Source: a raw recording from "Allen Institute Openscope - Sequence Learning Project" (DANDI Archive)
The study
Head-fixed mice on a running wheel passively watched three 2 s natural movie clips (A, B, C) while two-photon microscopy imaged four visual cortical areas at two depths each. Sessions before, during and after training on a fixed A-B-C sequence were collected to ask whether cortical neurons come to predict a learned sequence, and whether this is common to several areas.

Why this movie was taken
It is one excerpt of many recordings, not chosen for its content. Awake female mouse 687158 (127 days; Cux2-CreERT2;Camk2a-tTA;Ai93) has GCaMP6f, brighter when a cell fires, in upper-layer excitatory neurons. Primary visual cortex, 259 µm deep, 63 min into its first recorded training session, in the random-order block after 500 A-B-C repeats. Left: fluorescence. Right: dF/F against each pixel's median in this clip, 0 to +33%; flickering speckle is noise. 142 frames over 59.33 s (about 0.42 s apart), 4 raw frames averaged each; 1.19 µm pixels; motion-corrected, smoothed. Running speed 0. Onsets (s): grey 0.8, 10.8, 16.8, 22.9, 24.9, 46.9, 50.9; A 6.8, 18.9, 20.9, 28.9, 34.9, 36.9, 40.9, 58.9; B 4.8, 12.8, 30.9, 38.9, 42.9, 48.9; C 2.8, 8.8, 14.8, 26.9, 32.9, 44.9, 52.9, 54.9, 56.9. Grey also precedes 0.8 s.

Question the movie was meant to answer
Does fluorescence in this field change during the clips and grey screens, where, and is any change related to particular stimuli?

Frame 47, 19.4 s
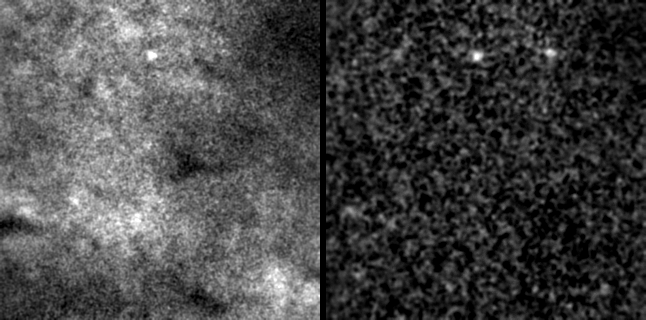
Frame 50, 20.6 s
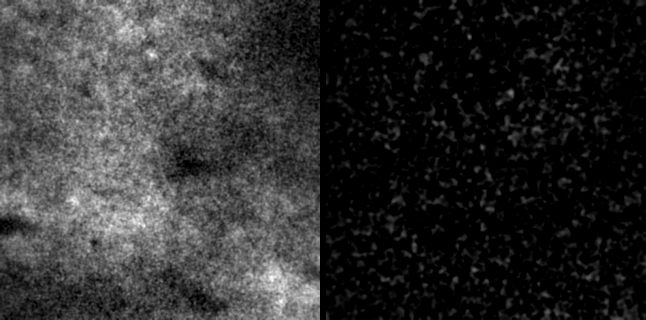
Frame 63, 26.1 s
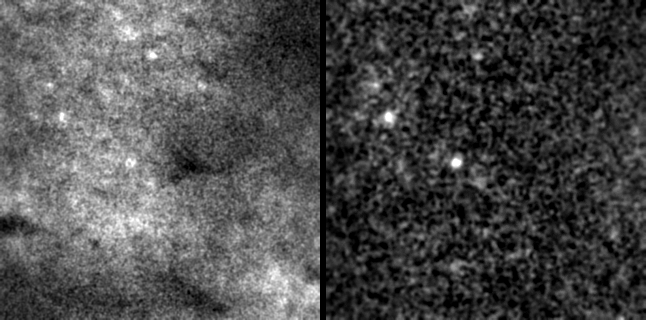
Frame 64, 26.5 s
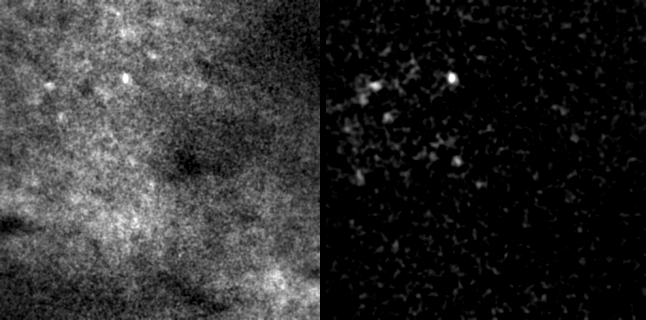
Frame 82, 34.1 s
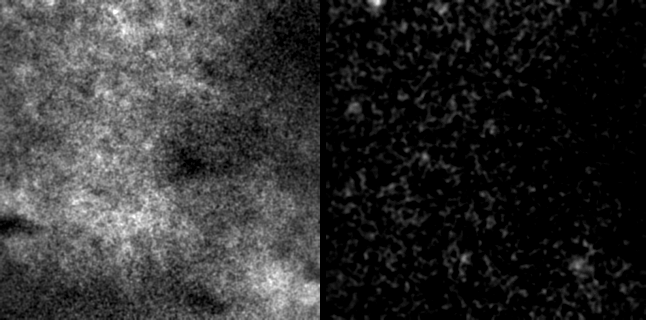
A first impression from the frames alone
Spontaneous grey-screen neuropil event seems to start on the right and end in the upper left. Seen: at 25.2 s dF/F is raised mainly on the right while grey continues. By 26.1 s it is raised everywhere. At 26.5 s only the upper left keeps a remnant, with several local sites active there, and at 26.9 s the field is dark. A left-sided remnant also appears as activity falls at 30.3 and 33.7-34.1 s, and the notes report a faint right-first rise at 18.9 s. The notes treat these as imperfect uniformity, not as an ordered sequence. Inference: the active state may cross the field, or the two sides may switch on and off at different times. Crossing a few hundred micrometres in about a second would be much slower than ordinary fast cortical travelling waves, so slow recruitment, uneven decay or slight tissue tilt must be considered.

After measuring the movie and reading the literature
Right side leads slightly, no crossing wave
In one grey-screen burst of background activity the right side of this visual-cortex field rose about half a second before the left and the upper left faded last, but the whole field peaked in the same frame; the same field in one mouse shows an average lead of only some 30 to 80 ms on three days, and its cause is untested.

At 25.2 s, with grey continuing, the neuropil of this V1 field rose on the right before the left: lower right +2.3% when upper left was -0.2%. At 26.1 s every quadrant was near +6%; a frame later only the upper left was near baseline. Noise on the contrast is about 0.1%, and frame 61 is the most lopsided of the 142. The first reader saw something real, in one event.

It is not a front crossing the field. The map steps between halves and then everything peaks in one frame; left trailed by 0.55 s rising but 0.01 s falling. Since left and right share most of their signal (r 0.93), shifting their difference against the shared signal gives an onset lag this large in half of surrogates, and the 17 onsets have median lag 0 (p 0.17). A shared surge plus a side-specific fluctuation suffices. Such half-second leads occur at 3 of 14 grey-screen onsets in this mouse, and one in the opposite order occurs in another. The cited left remnants at 30-34 s mostly shrink once slow drift is removed.

A smaller effect remains. On average the right leads by 0.035, 0.077 and 0.030 s in 3 of 3 sessions of this field, in 8 of 10 independent segments each, with similar maps (r 0.76-0.88). Three other mice and areas show no matching clear direction. So the proposed refutation, random direction, is not met here, but this is one mouse.

Its cause is untested. I first attributed it to clips, because grey frames showed almost no lag. That failed on re-checking: the contrast disappears when the window moves by 0.2 or 0.4 s. About 30-40 ms also remains after removing clip averages, though two confidence intervals barely exclude or touch zero. Directed recruitment, tissue differences (brighter blocks lag in 6 of 6 movies) and axial tilt remain open; brightness does not absorb the gradient.

Could processing create it? Averaging four frames, median baseline and smoothing act alike on both sides and cannot make a 0.55 s, 2% difference, but averaging makes every mean lag an interpolation below the 0.42 s interval. Scan order could add tens of milliseconds if the picture is rotated; differing gradients between movies argue against it as the whole cause. Lateral motion does not track the imbalance here, though weak correlations (0.24, -0.22) appear in one sister session; axial motion cannot be measured. The excerpt is one minute per session.

No source paper was found. Coherent V1 neuropil is known (PMC5519560); only the small day-stable lag is possibly new, and it needs raw frames and more mice.

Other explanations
1. Directed recruitment, right/lower right to upper left, about 20%. For: gradient in main -0.148, -0.100 s/mm (bootstrap SD 0.031, 0.038; 5.6 mm/s apparent); event windows right-first 15 of 16, 9 of 9 and 11 of 15 (overlapping windows, not independent); 8 of 10 independent segments in each session. Against: single event shows no front; event half-rise lags have median 0 and the shift test is not significant; delays are below the 0.42 s frame interval.
2. Fixed difference in signal composition or indicator kinetics, about 12%. For: the lag does not reliably differ between grey and clips; brighter blocks lag in 6 of 6 movies (plane-adjusted r 0.36-0.51). Against: the left-right slope survives adjustment for brightness (-26.7 ± 2.4 ms against 6.0; block errors not independent); it cannot explain a 0.55 s lead; slower left-side decay is not seen (lag-1 autocorrelation L 0.485, R 0.520).
3. Clip timing across receptive fields, about 3% for this grey event; possible part of the mean lag. For: L-R response to B replicates across sessions (r 0.96-0.97); C 0.51-0.98, A only 0.04-0.72. Against: grey-clip contrast not robust; residual lag remains.
4. Axial motion or tilt, about 4%. Running speed 0; xy residual SD 0.11 px; |r| of L-R with shift or image match at most 0.11 in main, but 0.24 (dx) and -0.22 (match) in rec_16015236. Not excluded without a z-stack.
5. Scan timing or noise, about 1% for the event. Checkerboard control 2 ms. Scan order could add tens of ms to the mean lag if the picture is rotated, but gradients differ between movies.

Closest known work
Nearest: PMC5519560 (opened in passages): mouse V1 layer 2/3 neuropil is highly coherent to at least 200 µm, with correlation falling about 11% by 200 µm and depending on brain state. Same: near-uniform V1 neuropil. Left as new: only a small, day-stable lag across one field in one mouse; no such lag was found in the passages read.
PMC9722264 (opened in passages): slow waves under sedation mostly anterior-posterior, mean S1-V1 delay 128 ms; widefield/photometry, millimetre scale.
PMC9376099 (opened in passages): stimulus-evoked travelling waves in awake mice; LFP, 3-6 and 30-50 Hz, hemisphere scale.
PMC5550430 (opened in passages): drug-induced interictal events in awake V1 fit a standing wave; pathological.
PMC8632658 (opened in passages): two-photon imaging with LFP in barrel cortex; different measurement.

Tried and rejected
- Clip-driven lag: my first reading; withdrawn, because it depends on the 0.4 s window (a check against). Per-session p there were 0.26, 0.015, 0.17; without rec_16015188 p 0.04-0.25 even at 0.4 s.
- Event half-rise and half-fall lags: scattered, median 0 in main, dominated by outliers.
- L-R regressed on the field derivative: overall p 0.008, rising only 0.33, falling only 0.26.
- One 6 s segment in rec_16015188 gave -10.65 s, a failed interpolation; counted as not right-first.
- Slower decay on the left; lateral motion.
- A script failed on an unsupported argument and was replaced.

